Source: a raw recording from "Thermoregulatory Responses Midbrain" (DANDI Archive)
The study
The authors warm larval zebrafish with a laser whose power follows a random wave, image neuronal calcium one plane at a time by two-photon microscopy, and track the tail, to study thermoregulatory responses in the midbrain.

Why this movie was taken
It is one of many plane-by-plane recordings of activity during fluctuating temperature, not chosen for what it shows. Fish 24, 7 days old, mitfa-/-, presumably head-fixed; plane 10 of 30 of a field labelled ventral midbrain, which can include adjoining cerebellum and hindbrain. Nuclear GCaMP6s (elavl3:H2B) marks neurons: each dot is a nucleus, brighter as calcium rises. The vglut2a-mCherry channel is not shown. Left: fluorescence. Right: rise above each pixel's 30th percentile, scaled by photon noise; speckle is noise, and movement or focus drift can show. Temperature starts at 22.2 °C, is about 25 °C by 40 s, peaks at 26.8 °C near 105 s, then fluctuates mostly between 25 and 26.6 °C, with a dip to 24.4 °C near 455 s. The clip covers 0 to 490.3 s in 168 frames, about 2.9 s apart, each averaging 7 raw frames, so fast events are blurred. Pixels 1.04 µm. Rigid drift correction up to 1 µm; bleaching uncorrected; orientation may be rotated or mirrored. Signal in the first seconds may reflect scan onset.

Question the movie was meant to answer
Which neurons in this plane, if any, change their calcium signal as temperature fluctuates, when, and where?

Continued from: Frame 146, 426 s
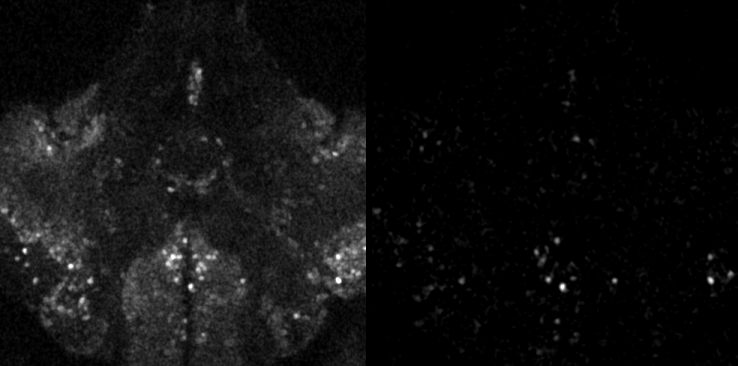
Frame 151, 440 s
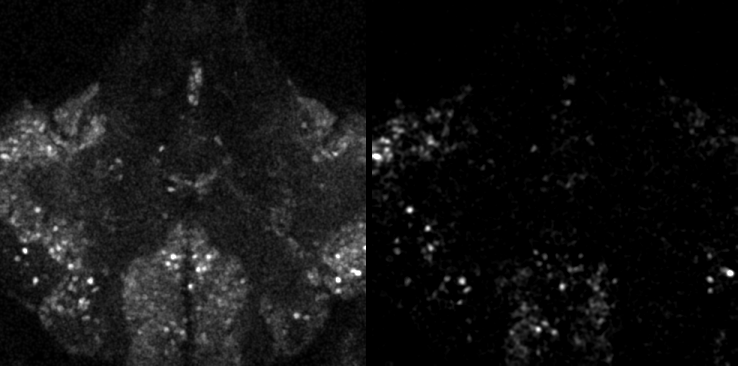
Falling temperature again recruits the medial neurons near the posterior tip: as it drops from 25.8 °C at 430 s to 25.2 °C at 440 s, they brighten from 437 s and roughly double by 440 s. At 440 s a broader event joins them. Neurons in the opposite posterior lateral territory and the anterior medial territory on both sides brighten widely, while the lateral group shows no broad burst. The opposite gain is faint at 437 s and much stronger one step later; a weaker gain appears in the matching posterior tissue on the group's side. The tail is still. The midline ring gives way to a front arc at that same step, so movement probably contributes, but a similar arc from 402 to 420 s came without this pattern, which favours some real firing. The opposite posterior cluster had been active after warming before, so its firing during cooling shows that temperature is not its only drive.

Before this, several nuclei in the opposite anterior band strengthen from 435 s and a new one flares at the lateral group's outer edge by 432 s, while the nucleus beside the midline slowly fades. These staggered changes suggest individual firing, with drift possible.

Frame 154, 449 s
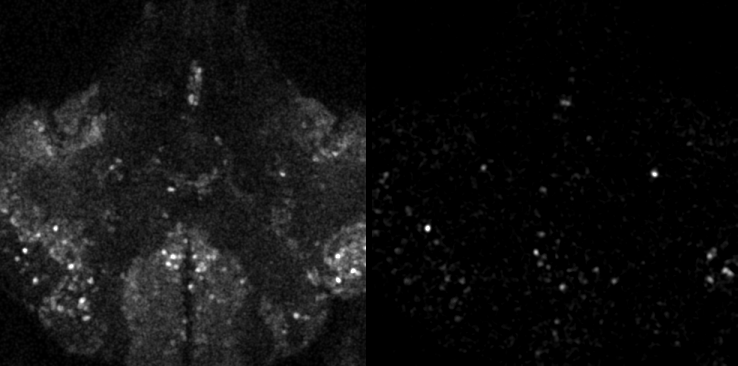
The broad firing in the opposite posterior lateral and anterior medial territories ends while the fish is still cool, at 25.2 °C, so these neurons do not track low temperature. Their signal is clearly weaker by 443 s and nearly gone by 446 s, a graded fall that fits calcium clearance and slow sensor decay. The medial nuclei near the posterior tip behave differently: they stay bright through 443 s and sink partway by 449 s, after temperature has paused between 440 and 445 s. That lag of several seconds suggests they report falling temperature rather than cold itself. A single nucleus in the lateral group that brightened in earlier coolings stays bright throughout.

Between 443 and 446 s, a bright nucleus and its neighbours in the opposite posterior territory vanish in one step, while an isolated nucleus on the lateral group's side appears and stays bright. The midline arc thins, so a slight focus shift probably contributes. One nucleus in the opposite band dims at 443 s, then becomes very bright at the same place through 449 s, consistent with renewed firing. Several lateral-group neurons are modestly active at 449 s, without a broad burst.

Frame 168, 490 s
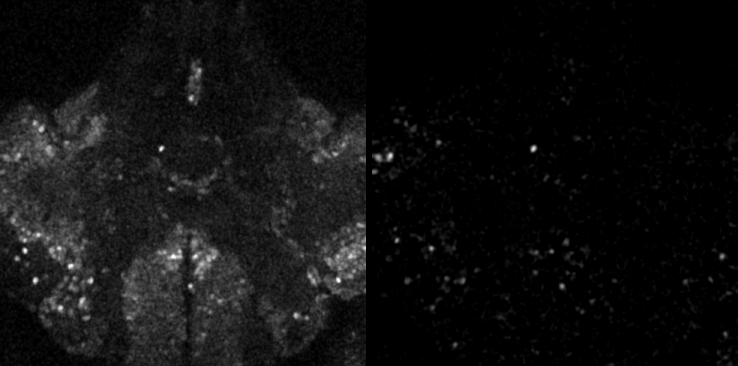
Two sets of neurons answer the temperature swings that close the recording, in opposite directions. Medial nuclei near the posterior tip, on both sides, peak at 455 to 458 s as temperature reaches its 24.4 °C minimum, dim to their lowest at 467 s as it jumps to 26.1 °C, and brighten again at 479 s as it slips to 25.5 °C. The cluster in the opposite posterior lateral territory does the reverse: it fires strongly at 470 s just after the jump, fades by 476 s, and returns at 490 s as temperature climbs to 26.4 °C.

The lateral group joins the cooling side only in part. Two neighbouring outer nuclei flare at 455 s, one of which brightened in earlier coolings. A patchy ring at 461 to 470 s coincides with the early depth coming back into view, so it may be partly refocusing. The clearest wave peaks at 479 s, with the medial cells, and is gone by 487 s.

A cell behind the opposite cluster stays bright after 476 s, and one nucleus beside the midline ring strengthens to 484 s and stays bright; both could be firing, although focus also shifts. Across the recording, the lateral bursts are the largest activity, but the medial neurons follow temperature best.

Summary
Neurons of this larval brain fire, calcium reaches their nuclei, and H2B-GCaMP6s brightens and then fades over seconds, giving a blurred record of spiking. Much of the opening signal is probably a scan-onset transient, since other fish show it too. Afterwards three populations stand out. Medial neurons near the posterior tip of the paired medial territory, on both sides of the midline, brighten whenever temperature falls, for example near 112, 182, 230, 297, 326, 414, 440, 456 and 479 s, and dim on rewarming. A cluster in the opposite posterior lateral territory brightens soon after warming, near 220, 341, 380 and 470 s, but also in a broad event at 440 s during cooling. One lateral group fires the largest bursts, near 20, 56, 94, 170, 244, 326 and 396 s, with weaker waves near 185, 255, 414 and 479 s. The brain repeatedly moved through focus, seen as a midline arc becoming a ring, so many other single-cell changes remain uncertain.

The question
Largely answered for this plane. A small set of medial nuclei, with a few elsewhere including one in the lateral group, follows the rate of cooling with a lag of about 6 s. Nuclei picked for this between 130 and 300 s kept it afterwards, with a median correlation of −0.6 with the rate of temperature change against about 0 for all nuclei, and time-shifted temperature gave nothing comparable. Cooling-linked nuclei also appear in other fish with different temperature records. The opposite posterior cluster is warming-linked, more loosely (correlation about 0.45 without the 440 s event). The lateral group tends to fire when temperature is flat or falling, but skips some coolings (141 s) and bursts without one (396 s), so temperature explains it only in part. Its first two bursts came with a still tail, so swimming is not required.

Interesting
1. The medial neurons sit on both sides of the midline and fade when cooling pauses, even at low temperature (449 s). This suggests they carry the direction of change, useful for deciding when to turn back toward warmth. Confidence is good that they follow cooling, because neighbours in the same focus do not; it is lower on rate versus level. Cooling steps held at different temperatures would test it.

2. Warming-linked and cooling-linked cells respond in turn to the same swing (456 and 470 s), as opponent thermal channels would. Confidence is moderate for the warming cluster, given its 440 s firing. Repeated ramps, with depth tracked by an activity-independent nuclear marker, would help.

3. The lateral group bursts without an equal partner across the midline (244 s), and its bursts often end as warming resumes (26, 65, 100 s). One-sided input, or local excitation that warming suppresses, could explain this. Confidence is low, because tilt could hide a partner and some bursts break the rule. Neighbouring planes and brief warming pulses during a burst would test it.

